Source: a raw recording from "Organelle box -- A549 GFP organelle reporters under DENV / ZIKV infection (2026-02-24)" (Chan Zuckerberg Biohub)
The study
Live A549 human lung adenocarcinoma cells, each well carrying one GFP-tagged organelle marker, were imaged in 3D every 6 h on a spinning-disk confocal under four conditions: two uninfected replicate wells, Dengue virus and Zika virus. The collection pairs organelle reporters with label-free phase.

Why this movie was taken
It is one uninfected control field, from well B1, to set beside infected fields with the same marker and fixed contrast. Left: GFP-tagged MAP4, marking microtubules, as the archive's maximum projection, which may not span the cells' whole depth; gamma 0.7, and the brightest parts can saturate. Right: label-free phase of the same field, one plane, reconstructed from brightfield. Machine-predicted nucleus and membrane channels are not shown. Scale 0.352 µm per pixel. There are only 4 frames, at 0, 6, 12 and 18 h after the first; filming began a few hours after virus was added to the infected wells. Cells can move, divide or detach unseen between frames. Bleaching, drift and focus are uncorrected. Fields of one well may overlap and are not independent replicates. Nobody chose this field for what it shows.

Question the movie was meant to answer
Without virus, what do the microtubule marker, cell shape and cell number do over 18 h, if they change at all?

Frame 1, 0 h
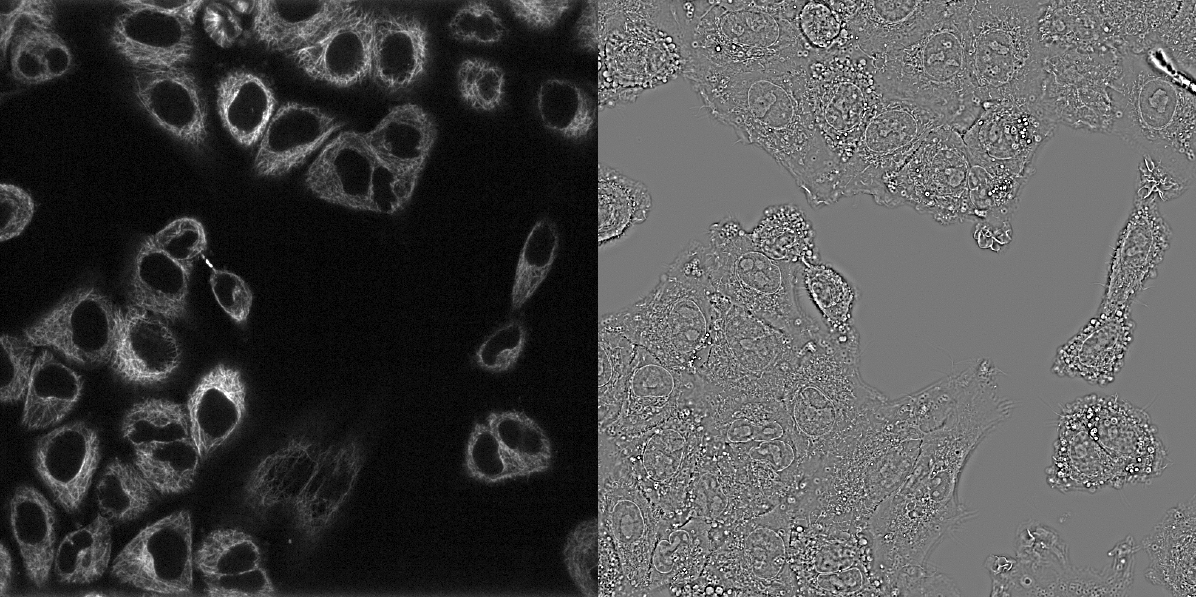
These A549 lung epithelial cells build an interphase scaffold of microtubules, dynamic tubulin polymers that carry organelles, help position the nucleus and support cell shape, and that are rebuilt into a spindle at division. MAP4 binds along the lattice and stabilises it, so GFP-MAP4 reports MAP4-decorated polymer rather than total tubulin. In other cells, Zika virus draws microtubules into a cage around its assembly compartment [PMC8699624]; this uninfected field shows what the network, cell shape and cell number do without virus.

At the start most cells are in interphase, with fine filaments caging about 40 dark nuclei that exclude MAP4. Phase shows them joined in islands around open substrate, nearly 30% of the field, which leaves room to spread and divide. Their cytoplasm extends well beyond the MAP4 signal, probably because the projection misses the thin basal margins; this could also explain the faint networks of two broad, flat cells side by side at the island edge, separated by a boundary in phase, though lower expression is possible. Thin ruffled margins already reach into the bare ground from below.

The population is cycling. Two cells at the island border are still joined by a brilliant, narrow bridge with a dark gap, as expected of a midbody, where dense, overlapping microtubules await abscission. A small rounded cell in the upper island has thick microtubule bundles fanning around a dark, nucleus-like shadow rather than a spindle in diffuse cytoplasm, so it has probably just left mitosis. Many cells hold refractile granules, perhaps lipid droplets or vesicles, so granularity alone does not indicate infection.

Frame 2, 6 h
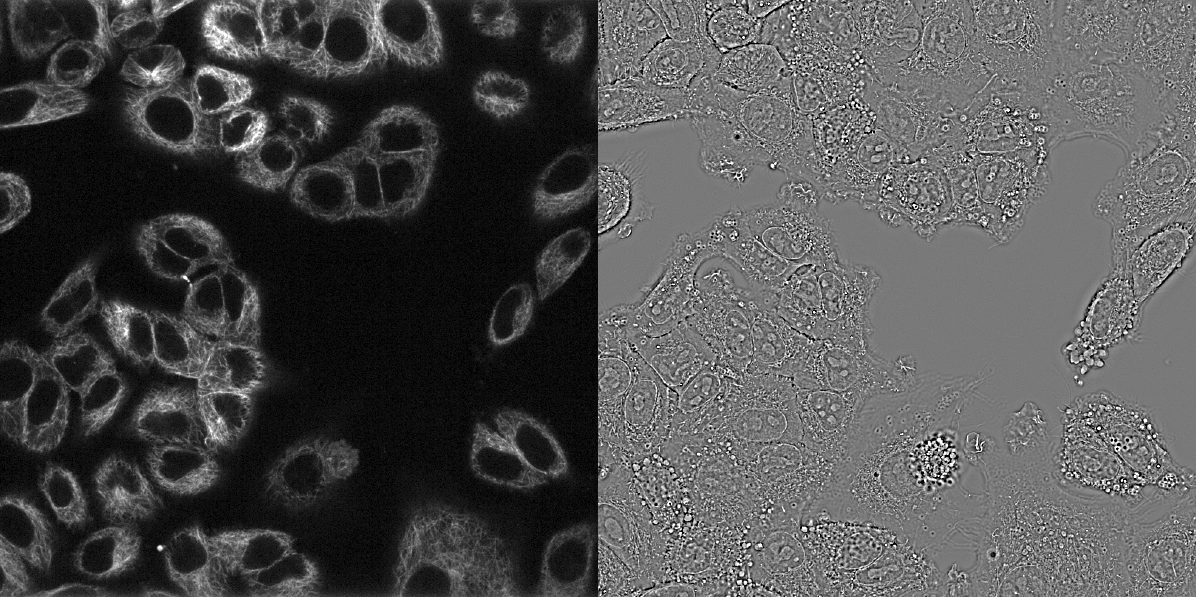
The uninfected cells keep dividing and rebuild the interphase scaffold after each division, while one probably dies. The single brightly labelled cell in the upper island gives way to two smaller, similarly bright neighbours, probably its daughters. Just beyond them two compact, poorly spread cells now lie in or near the places of a flat cell and the earlier rounded one; one has microtubules fanning from a single bright focus beside its nucleus, as in a cell re-forming its array after division, though their parent is uncertain. At the lower island's border, cells that were compact around the bridge are now broader, with fuller networks, and phase shows them flattened into the sheet. A bright midbody-like spot still lies between two of them; it could be the earlier bridge shortened before abscission or a newer division. A second bright spot, lying free beside a cell lower in the island, resembles a midbody remnant left after abscission.

Of the two faint flat cells, only one keeps a filament cage. Beside its nucleus, about where the other cell's nucleus lay, is a rounded, densely granular body with patchy MAP4 and no clear nuclear shadow. The second cell has probably rounded up and died, although no death marker was used and a body from elsewhere is possible.

Cells also spread into open ground, which falls from nearly 30% to about 18% of the field: a very broad cell with an open meshwork now fills the area where ruffled margins were reaching in from below. Nuclear shadows number a little over 50. Elsewhere networks remain filamentous, with no general collapse; such isolated granularity needs no virus.

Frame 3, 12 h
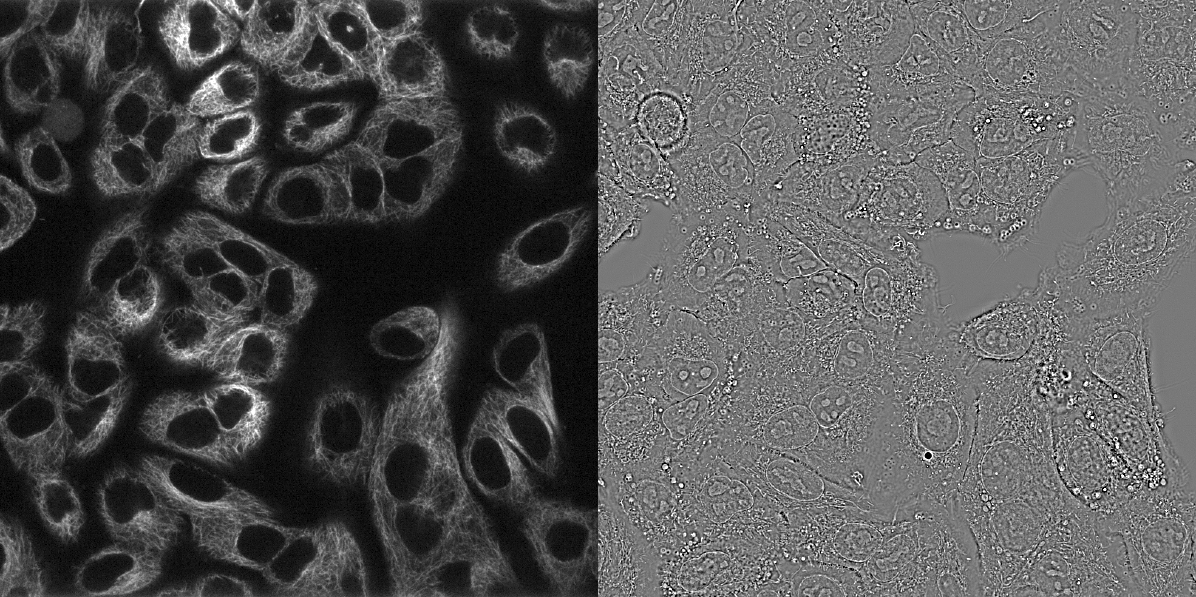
The uninfected cells are closing the sheet by spreading, migrating and probably dividing. Open substrate has shrunk from about 18% to 5% of the field in phase, leaving small gaps, and nuclear shadows have risen to about 60. The broad cell below has extended upward, or been replaced by a similar one, and its microtubules now run in long arrays along its axis, as expected of a polarised, spreading cell. It contains two nuclear shadows, so it could be binucleate or two closely apposed cells. An ovoid cell beside its tip may have migrated from one of the right-hand pairs.

The surviving faint flat cell, or one like it, now has a fuller filament cage and no adjoining granular body. The probable dead neighbour has therefore been cleared or displaced; a granular patch in phase near the broad cell's tip may be its remains, but the link is a guess.

The midbody-like bridge and the free spot seen at 6 h are both gone, consistent with abscission and loss of remnants. One cell at upper left has rounded into a smooth, refractile sphere with diffuse MAP4 and no resolved filaments. It lacks the clustered granules of the 6 h body and is more probably mitotic, with its spindle outside the projection, than dying. Elsewhere the networks remain filamentous.

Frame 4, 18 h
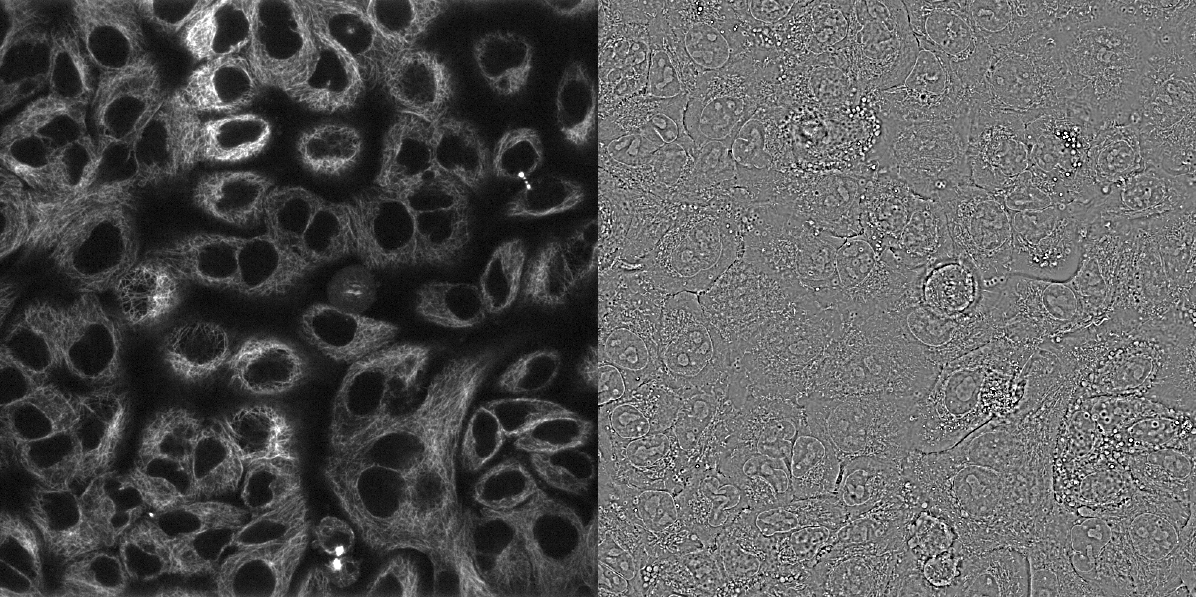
The uninfected population is still cycling as it closes the sheet, and it is caught here at several stages of division. A rounded cell in the middle carries short, bright MAP4 streaks in a diffuse cytoplasm, probably part of a mitotic spindle after the interphase network has disassembled. This favours the mitotic reading of the similar round cell at 12 h, whose place is now crowded by three close nuclei, perhaps including its daughters. At upper right, where one cell stood, two flattening cells share a narrow bridge with paired bright spots, as expected of a midbody. Two small, still rounded cells at the lower edge have a similar bridge, probably at an earlier stage of exit from mitosis. At the right, where a tight granular pair lay, four or five compact, narrow cells now lie packed together, as if the pair had divided unseen, though neighbours may have joined. Nuclear shadows have risen from about 60 to about 80.

Phase shows essentially no open substrate left. MAP4-dark lanes persist over covered ground, supporting thin margins missed by the projection, but they have narrowed, probably because packed cells stand taller or overlap, with out-of-focus light perhaps adding. The broad cell's territory now has several nuclear shadows, so it may be multinucleate or overlapping cells; a granular, MAP4-poor pocket beside its uppermost nucleus may be engulfed debris. Interphase networks remain filamentous, without general collapse.

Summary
A549 cells keep their interphase microtubules as a filamentous cage around the nucleus, dismantle it to divide, and rebuild it in the daughters. GFP-MAP4 reports the polymer it decorates.

At 0 h the cells formed islands around bare substrate. Most were in interphase, with one midbody-like bridge and one rounded cell probably just leaving mitosis. By 6 h a brightly labelled cell had given way to two similar neighbours, probably daughters, cells near the bridge had flattened with fuller networks, and a broad cell had spread in from the field's margin. One of two faint flat cells was replaced by a granular, rounded body, a probable death. By 12 h spreading, migration and probably division had closed much of the gap, long aligned arrays filled the broad cell, and one round, probably mitotic cell had diffuse MAP4. At 18 h essentially no open substrate remained, and a probable mitotic cell, two midbody-like bridges and a compact group where a pair had been showed that division continued as the sheet closed. Loss of contact with free space had not visibly stopped the cycle. Divisions and movements between frames are inferred.

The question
The movie answers it partly. Interphase networks stayed filamentous in all four frames, with no general collapse; change was local, as division figures (0, 6 and 18 h, probably 12 h) and aligned arrays in the broad cell (12 and 18 h). Cells spread and packed into a continuous sheet: open substrate in phase fell from about 29% to 18%, 5% and essentially none. Nuclear shadows, counted by eye, rose from about 42 to 54, 62 and 81, so they nearly doubled, through probable division plus possible entry from outside. Division rate, total deaths and MAP4 amount per cell remain unresolved, because cells cannot be followed securely across 6 h gaps and bleaching and focus are uncorrected. One field cannot stand for all uninfected cells.

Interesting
1. Rounded cells at 12 and 18 h carry mostly diffuse MAP4, while midbody-like bridges are brilliant (0 and 18 h). Mitotic phosphorylation is reported to lower MAP4's affinity for microtubules [PMC12830715], so MAP4 may reload at exit. However, several rounded cells in other uninfected fields show bright spindles in dim cytoplasm, so MAP4 does not simply leave the spindle, and a spindle missed or clipped by the projection is the likelier reason at 12 h. Confidence in reloading is low. Test: minute-scale full-depth imaging with tubulin and DNA labels, and phosphosite mutants.

2. Bright cells persist in the same part of the upper island from 0 to 18 h, apparently one becoming two by 6 h. MAP4 level may be inherited within a lineage, or cell thickness may differ. Confidence is low to moderate. Test: lineage tracking with a volume marker and total tubulin staining.

3. The broad cell's territory holds two nuclear shadows at 12 h and more at 18 h, beside long aligned arrays. Failed cytokinesis, fusion or overlapping cells could explain this. Confidence in multinucleation is low. Test: membrane and DNA labels in 3D, filmed every few minutes.

4. An uninfected cell probably died by 6 h, and granular material lies in or near the broad cell's territory at 12 and 18 h. Neighbours may engulf such remains, but the link between these bodies is a guess. Confidence in death is moderate and in engulfment low. Test: a caspase reporter and membrane label, filmed every few minutes.

